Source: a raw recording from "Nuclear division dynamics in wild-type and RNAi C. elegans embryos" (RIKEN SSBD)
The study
A collection of 3D time-lapse DIC recordings of early C. elegans embryos, either wild type (N2) or with one gene silenced by RNAi, made to measure nuclear division dynamics.

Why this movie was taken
It is one recording of many, not chosen for what it shows, and may be uneventful. It films one embryo after RNAi of glp-1 (F02A9.6), a gene encoding a Notch-family receptor. The collection has another glp-1 RNAi recording and wild-type ones for comparison. Imaging is label-free DIC: there is no fluorescent marker, and grey levels reflect optical relief, not the amount of any molecule. The six panels are six focal planes of the same embryo, 3.5 µm apart, in reading order (left to right, top row then bottom), so a nucleus can pass from one panel to the next. Scale 0.158 µm per pixel. 180 frames, 40 s apart, 0 to 119.3 min from the start of recording; time since fertilisation is not recorded. Anterior is not marked. Each frame was shrunk and divided by its median brightness, so overall brightness changes cannot be interpreted. 19 frames are missing and black; these are gaps in the copy, not events. No treatment during filming is stated.

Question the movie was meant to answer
When and where do nuclei divide in an early embryo after glp-1 RNAi, and does this differ from wild type?

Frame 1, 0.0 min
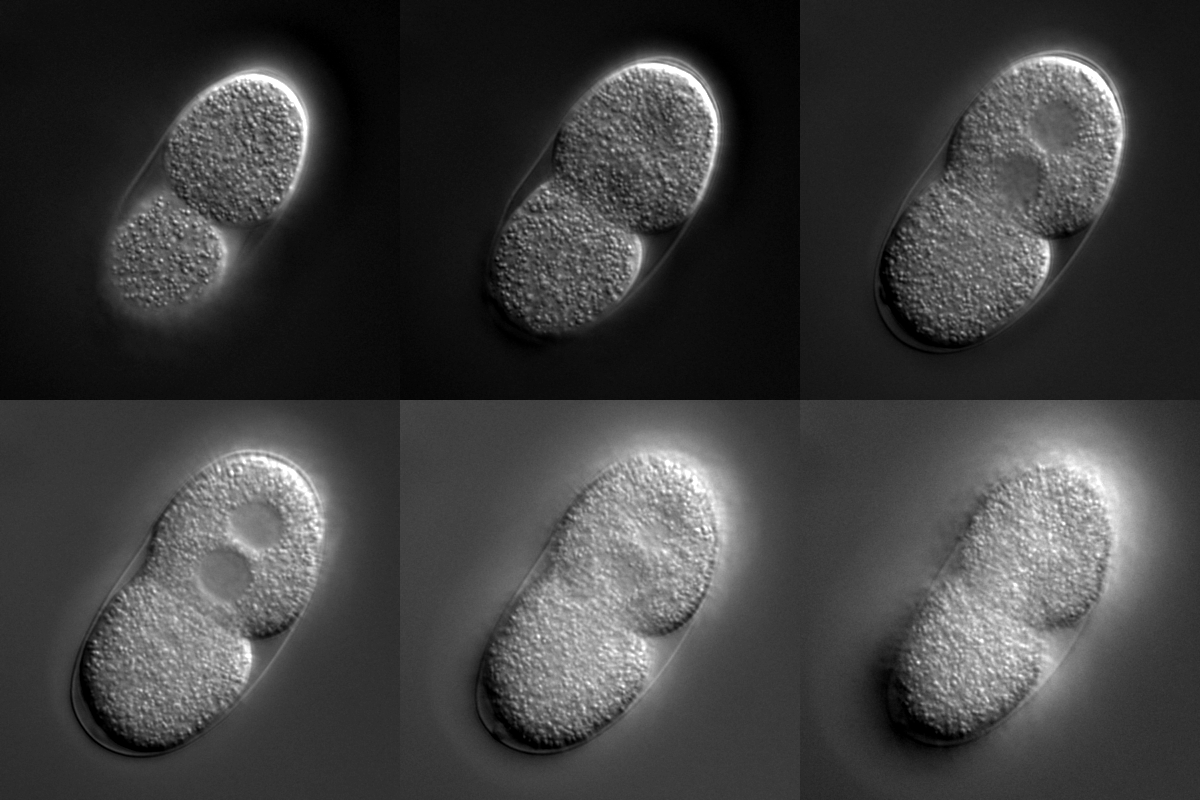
This is a one-cell C. elegans zygote in late prophase, with its egg and sperm pronuclei coming together before the first mitosis. Both appear as smooth discs that exclude yolk granules, sharpest in the two middle planes. They lie close together in the same half of the cell, still separated by granular cytoplasm. The waist is most likely the pseudocleavage furrow, a transient ingression of the actomyosin cortex during polarisation. It is deep on one side, but cytoplasm runs through it in the middle planes and the other half holds no visible nucleus, so this is not a two-cell embryo.

In wild type, the egg pronucleus travels on microtubules from the sperm centrosomes and meets the sperm pronucleus in the posterior half. By that logic, the half containing the pronuclei is probably posterior, and the disc nearer the furrow is probably the egg pronucleus. The pair then centres, and an off-centre spindle produces a large AB and a small P1.

GLP-1 is a maternally supplied Notch receptor, made in AB descendants. It receives P2's signal in ABp at the four-cell stage, and later MS's signal in ABa descendants. Its loss should therefore alter fates, and perhaps later division timing and positions, rather than this stage, which looks ordinary.

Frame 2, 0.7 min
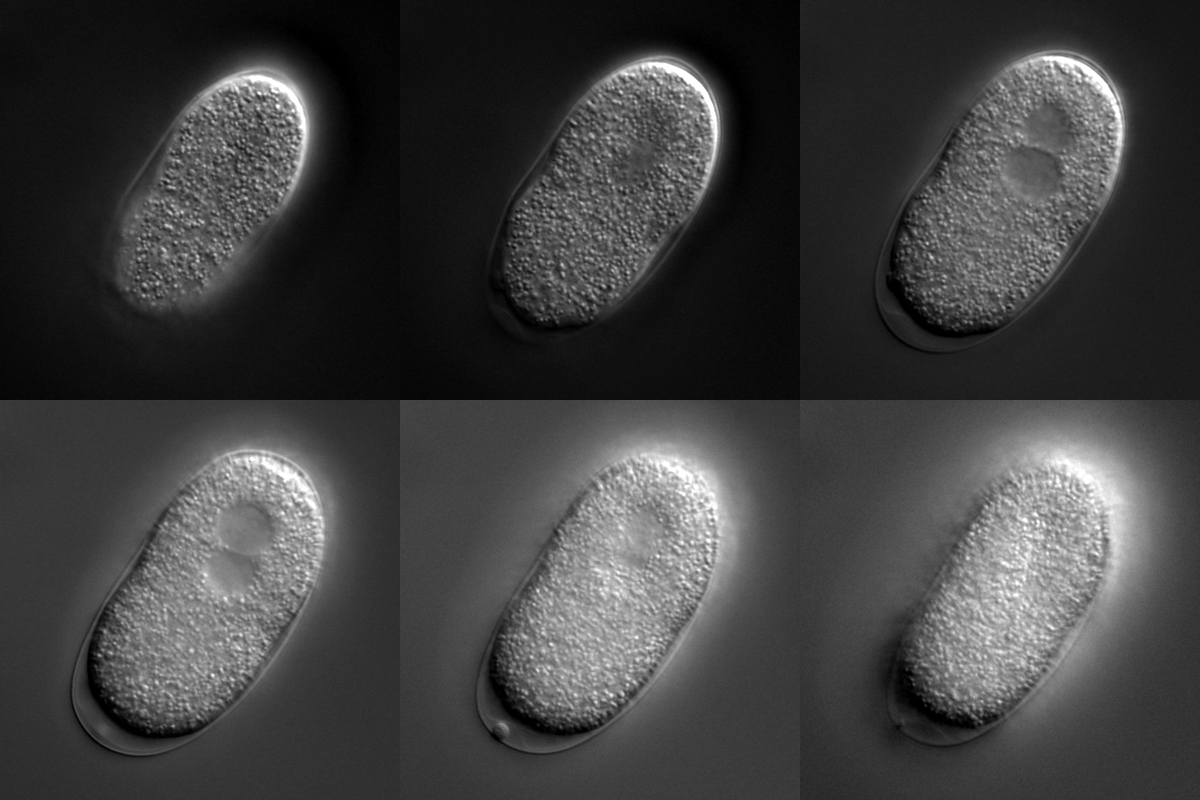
The two pronuclei have met. The granular cytoplasm that separated them is gone and they now press together with a flattened interface, still well inside the probable posterior half. Both moved toward each other by a similar distance, roughly 1.5 µm in 40 s, so the sperm pronucleus and its centrosomes travel too, while dynein probably draws the egg pronucleus along their microtubules. Both outlines remain smooth, so nuclear envelope breakdown has not happened.

The furrow has relaxed almost completely in all six planes within 40 s, leaving one continuous ovoid cell. That confirms it was pseudocleavage rather than cytokinesis. In wild type, this furrow regresses around pronuclear meeting, probably as the anterior actomyosin contractility that built it subsides. As the cell rounds out, it leaves a wider fluid gap inside the eggshell at the far end. A small round body there is probably a polar body, which would support that end being anterior.

Nothing here points to an effect of glp-1 loss.

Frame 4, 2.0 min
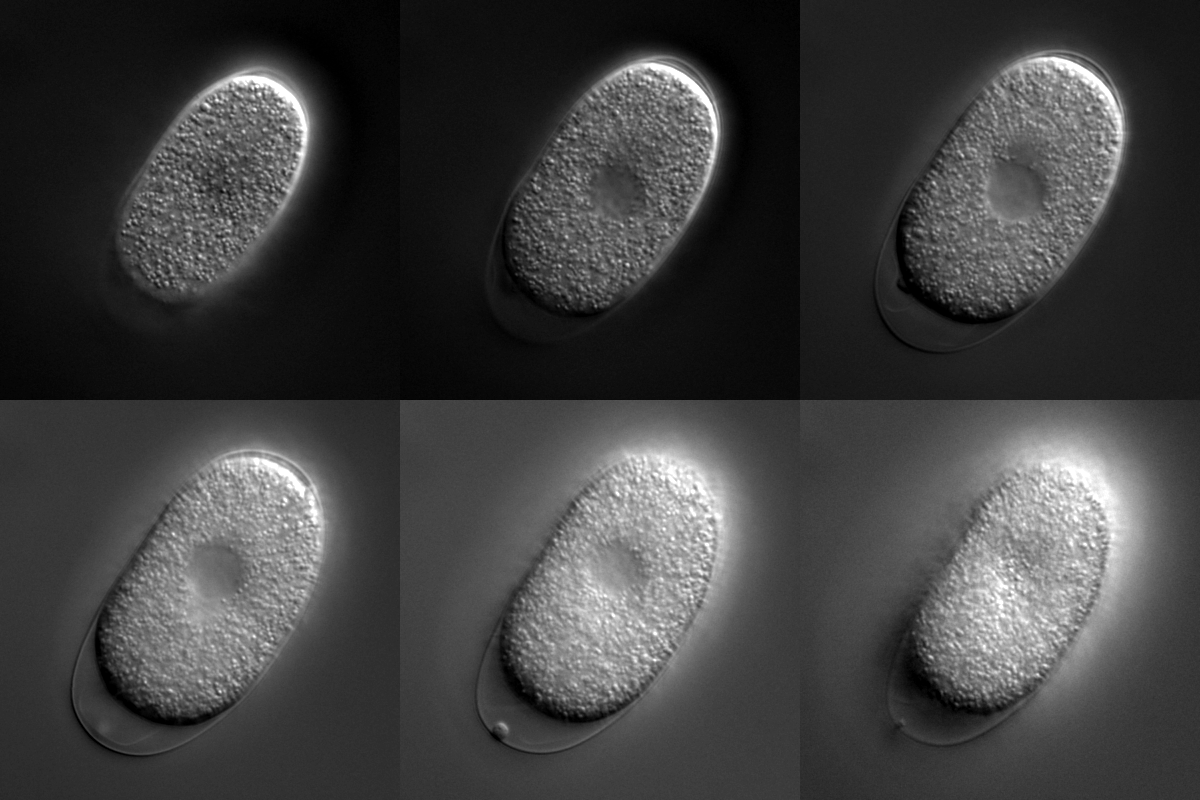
The joined pronuclei are centring and rotating as one unit, which will set the axis of the first spindle. The pair has moved roughly 6 µm in 80 s, from the probable posterior half to about mid-cell. It tilted on the way: at 1.3 min each pronucleus was sharp in a different middle plane. Now a single disc appears in each of four successive planes, spanning about 10 µm of depth. That fits two pronuclei stacked along the viewing axis better than fusion, which C. elegans pronuclei do not undergo before mitosis.

In wild type, dynein pulling on astral microtubules drives this centration and turns the two centrosomes onto the long axis. The stacking, perpendicular to that axis, fits such a turn. A granule-poor patch on the posterior side of the pair may be one centrosome's aster, or the blurred edge of the deeper pronucleus, which still lies slightly toward the posterior.

The outlines remain smooth, so the nuclear envelopes are probably intact. The cell has rounded further, opening a gap at the posterior eggshell too. No glp-1 effect is apparent.

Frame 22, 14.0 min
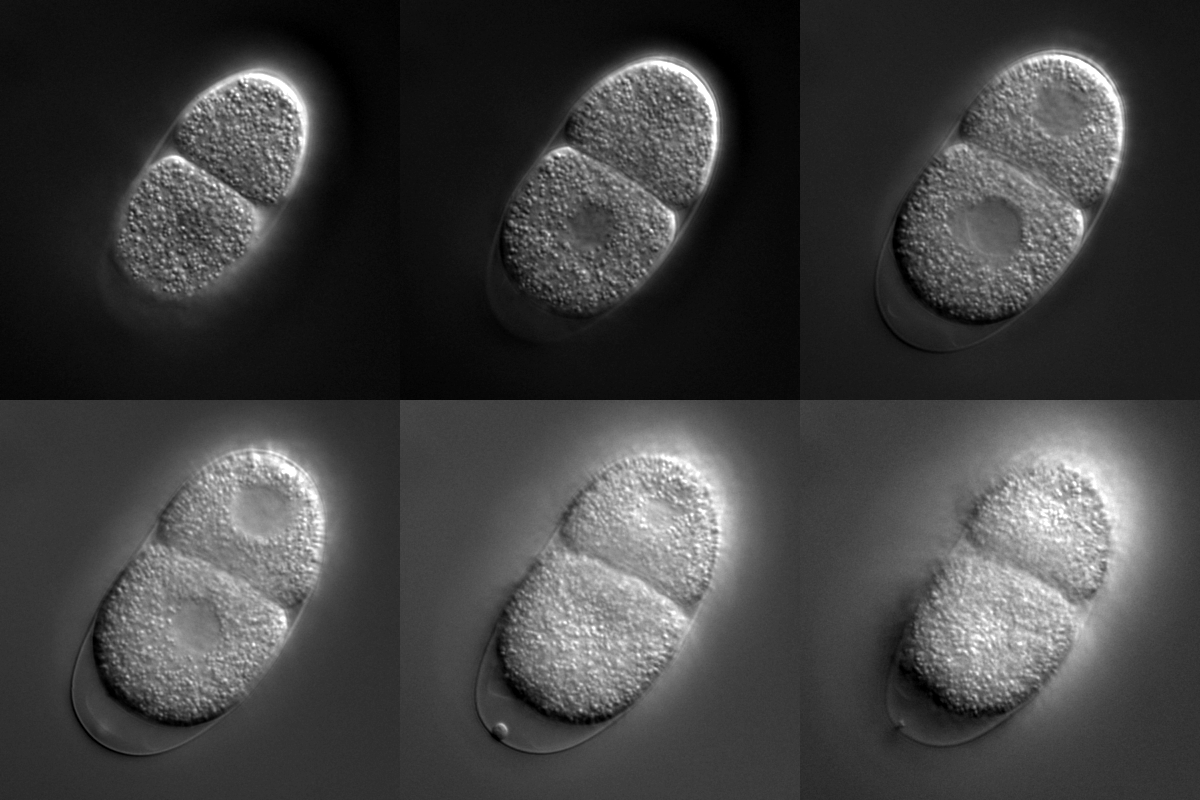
The zygote has divided asymmetrically into a larger AB and a smaller P1, both now in interphase. The pronuclei were fading at 4 min and indistinct by 6 min, consistent with envelope breakdown and spindle assembly. The furrow first notched the cell at 6.7 min and cut in from both sides by 7.3–8 min, and by 10 min a boundary crossed the embryo. It lies nearer the former pronuclear end, as expected if stronger posterior pulling on astral microtubules displaced the spindle. The larger cell occupies the end with the probable polar body, strengthening the earlier anterior-posterior assignment.

Nuclei reappeared by 10 min and have since swelled, probably by importing protein through rebuilt envelopes. AB's nucleus began near the new boundary and moved to its cell's centre. It now measures about 10 µm, against about 8–9 µm for P1's, which sits toward the posterior. In wild type AB enters mitosis first, and its slightly larger nucleus fits that, though size alone does not show cycle stage. No glp-1 effect is evident or expected yet.

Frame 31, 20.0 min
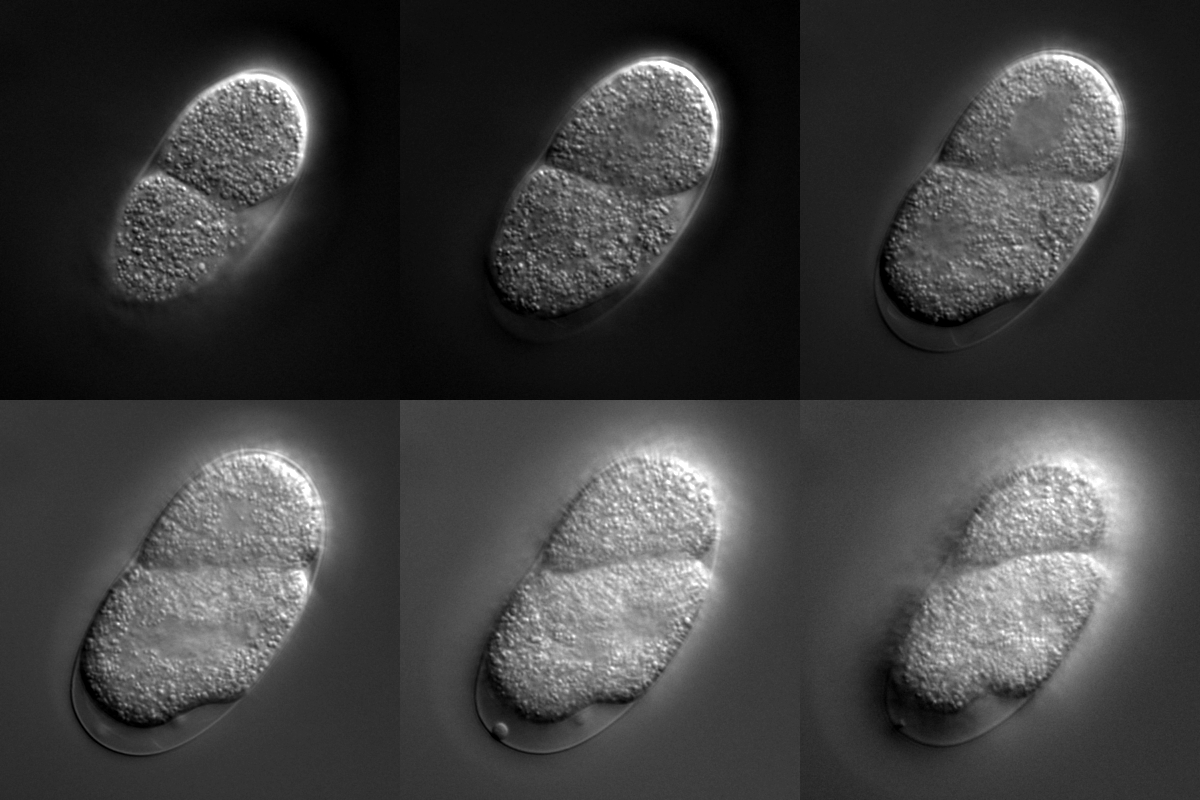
AB is dividing ahead of P1, and its elongating spindle is reshaping both cells inside the eggshell. AB's nuclear outline was already breaking up at 17.3 min, and by 18.7 min a granule-poor spindle region stretched across the embryo's long axis. By 20 min clear patches lie toward opposite sides of AB in different planes, so the spindle is tilted in depth. A notch in AB's anterior surface marks the start of cytokinesis.

P1 kept a round nucleus until 18.7 min. It is now angular and elongated roughly along the long axis, suggesting envelope breakdown and early spindle assembly. In wild type P1 also lags AB by about two minutes, partly through its lower PLK-1 and stronger checkpoint delay.

The AB–P1 boundary has swung round as AB lengthens obliquely, probably because the shell confines it. The AB end pushed alongside P1 is probably the future ABp, the cell that normally receives P2's GLP-1-dependent signal. This sequence looks ordinary; any signalling defect should come later.

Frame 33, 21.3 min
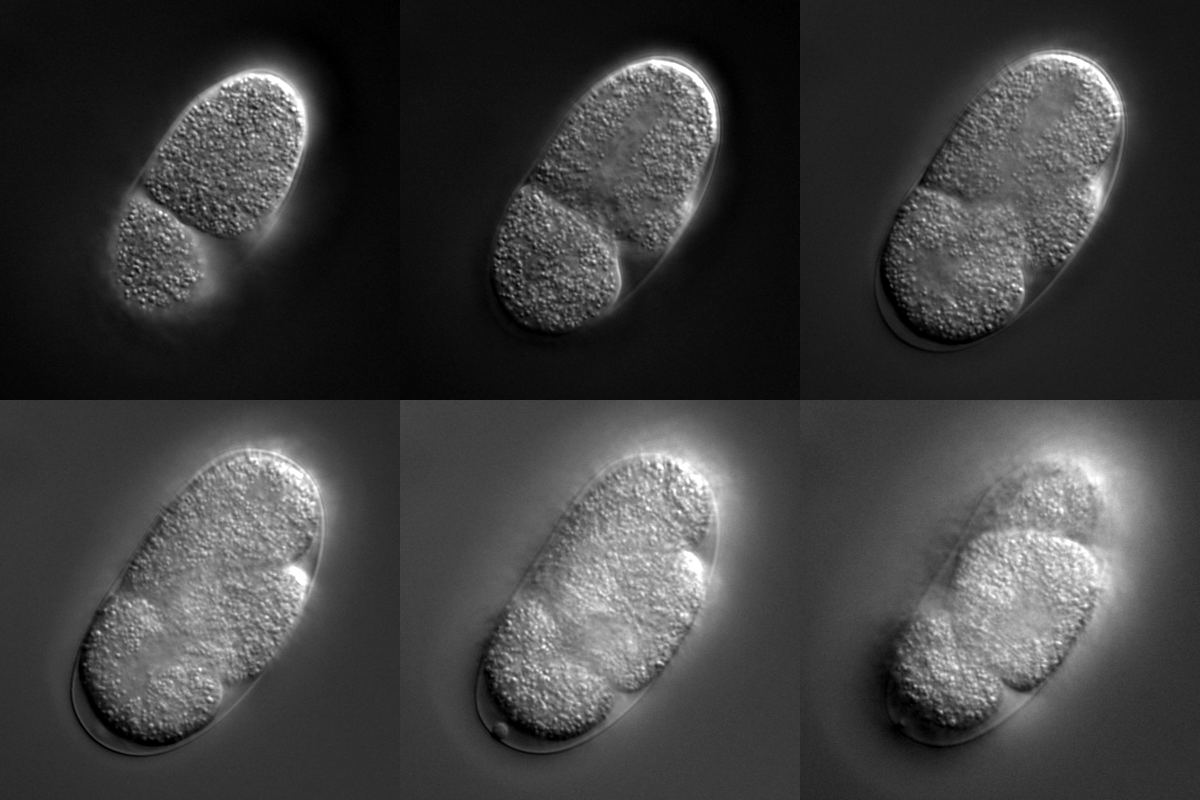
AB is now well into cytokinesis, and its daughters are being arranged at different depths. The shallow anterior notch has become a deep cleft within 80 s, as expected of a contracting actomyosin ring placed by the anaphase spindle. The rounded anterior daughter, probably ABa, is cut off by clefts on both sides in the deepest plane. In the middle planes its boundary with the other daughter is less distinct, so abscission cannot be assumed. Granule-poor patches in each daughter probably mark separated spindle poles or re-forming nuclei.

The probable ABp now dominates the deepest plane, while P1 has slid forward over it in the shallow planes. This oblique packing probably reflects AB elongating inside a confining eggshell. If P1's leading end becomes EMS, the ventral side faces the shallow planes.

P1 has lost its distinct nuclear outline, and clear zones stretch along its long axis across two planes, suggesting a tilted spindle. It has no furrow of its own yet. The AB-before-P1 order persists, with no evident glp-1 effect.

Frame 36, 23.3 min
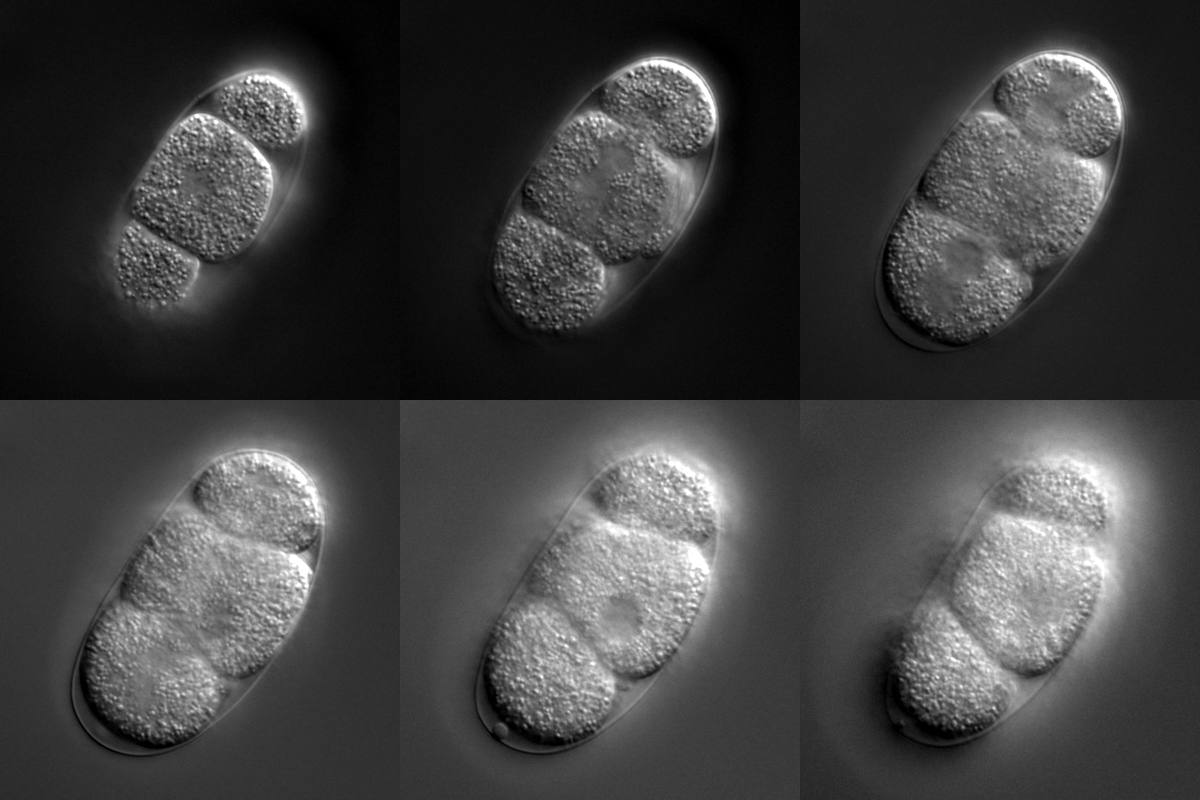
The embryo has reached the four-cell stage, as P1 divides into EMS and P2 and the AB daughters rebuild their nuclei. P1's first visible indentation comes at 22.0 min, becomes a deep furrow by 22.7 and looks complete in the shallow planes by 23.3. That puts its furrow about 2 min behind AB's, close to the wild-type lag. P2, at the posterior tip, looks smaller than EMS, so the germline lineage has probably kept its asymmetric cleavage.

A continuous boundary now separates ABa from ABp. Each holds a clear, granule-free nuclear region, best defined as a small disc in ABp. The less sharply outlined patches in EMS and P2 are probably at an earlier stage of exit from mitosis.

EMS fills the shallow planes, supporting the earlier ventral assignment. ABp abuts P2 in the deeper planes, whereas ABa appears kept away. In wild type, P2's APX-1 signals through GLP-1 at this contact. RNAi should block reception, not the contact itself, so normal geometry says nothing about ABp's fate.

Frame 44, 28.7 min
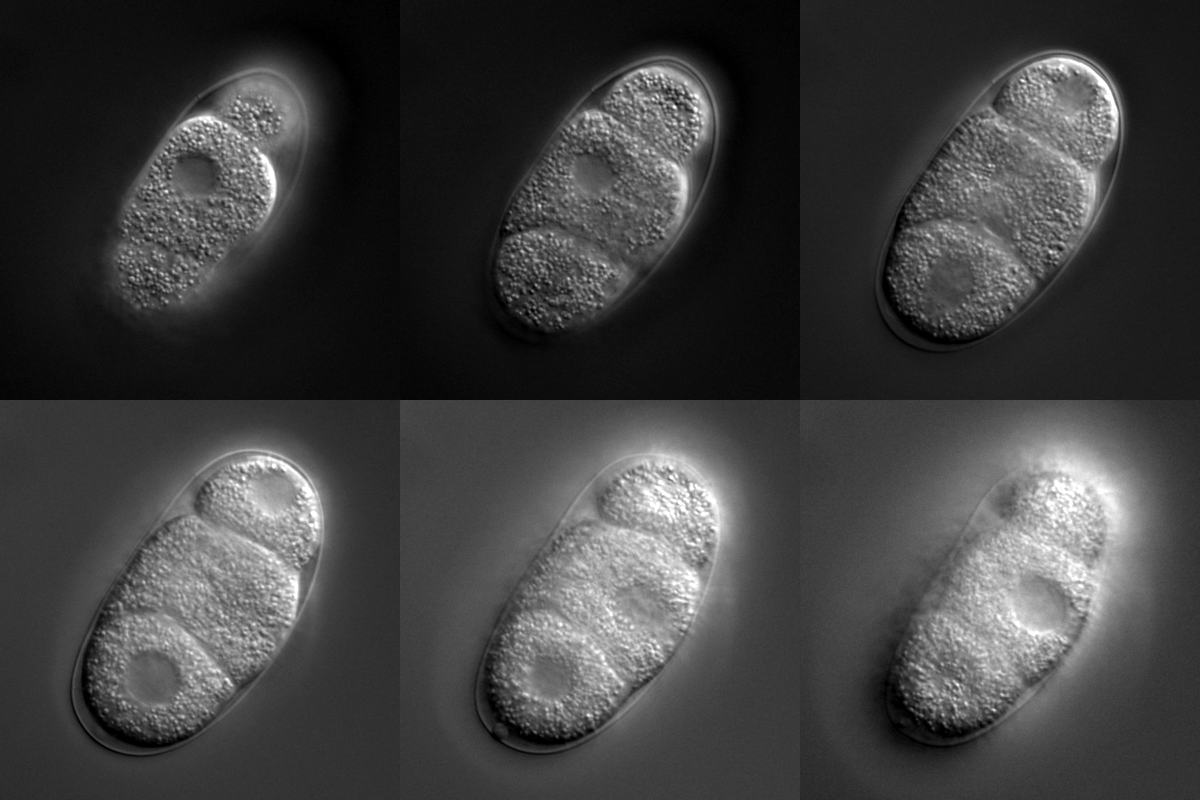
The embryo is in four-cell interphase: all four nuclei have re-formed and enlarged, and the sister cells have spread against their neighbours. The ABa and ABp nuclei were clear discs by 24 min. EMS's became distinct around 25–26 min and P2's is plain by 28 min, so the AB lineage's lead persists. Swelling probably reflects nuclear import and chromatin decondensation after mitosis; the AB nuclei now measure roughly 7–8 µm, while P2's looks smaller. All outlines remain smooth, with no sign of renewed mitosis.

ABp's nucleus has moved deeper, away from EMS, and EMS's has settled into the shallowest planes near its P2 side. Meanwhile the deep clefts around the rounded cells have largely closed. Relaxing cortical tension after division, together with cadherin adhesion, probably drives this flattening.

In wild type, P2 signals to ABp through GLP-1 during this stage. The contact still appears present, but DIC cannot show whether ABp responds.

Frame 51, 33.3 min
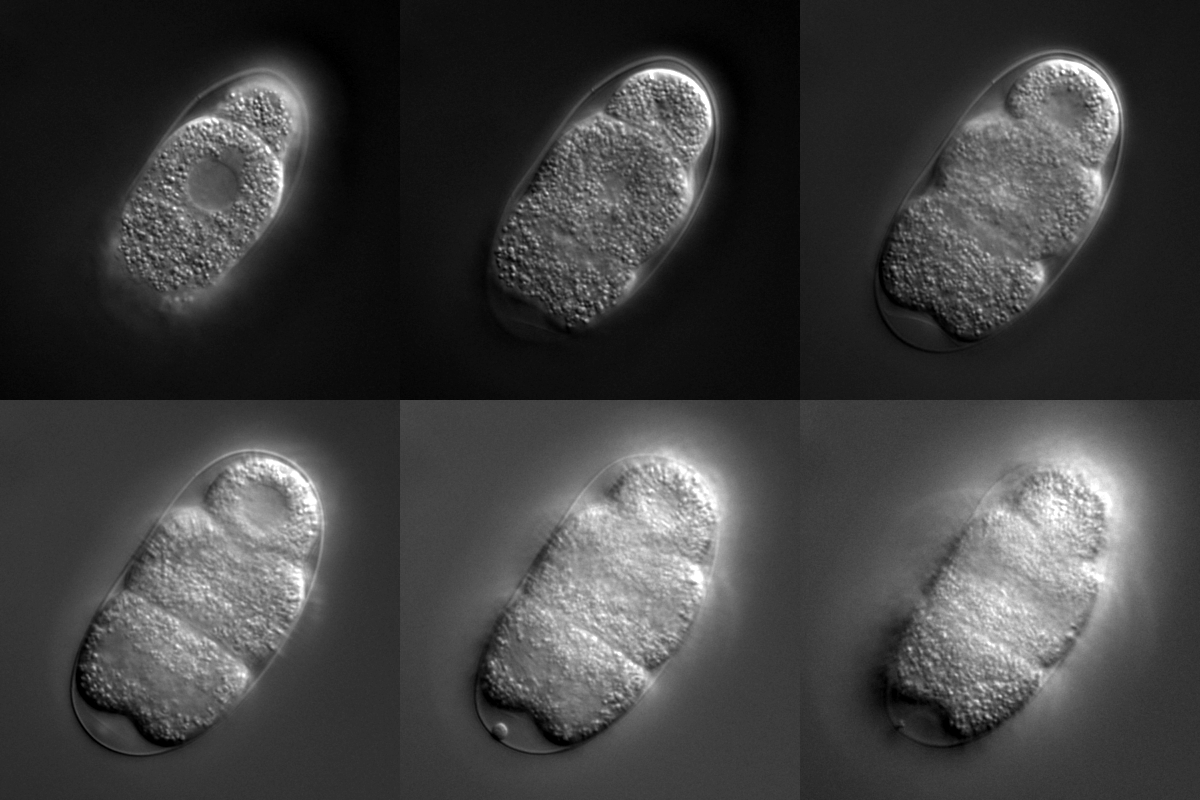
ABa and ABp have entered mitosis almost together, while EMS and P2 remain in interphase or early prophase, so the AB lineage keeps its lead. Both AB nuclei were still distinct at 30.0 min, had largely faded by 32.0 and were gone by 32.7, consistent with envelope breakdown and spindle assembly. By 33.3 min ABa has a notch at its anterior surface, visible through several planes. This places the furrow about 13 min after AB's and within 40 s of a smooth cortex, showing how quickly the contractile ring acts once anaphase begins.

The notch lies near the long axis and splits ABa into two side-by-side lobes, so its spindle is probably transverse. In wild type ABa and ABp both divide roughly left–right, which fits the ventral assignment for the shallow planes. ABp has broadened across the embryo, with no clear furrow yet.

The EMS and P2 nuclei keep smooth outlines. This synchrony and orientation look ordinary, so glp-1 loss has no visible effect yet.

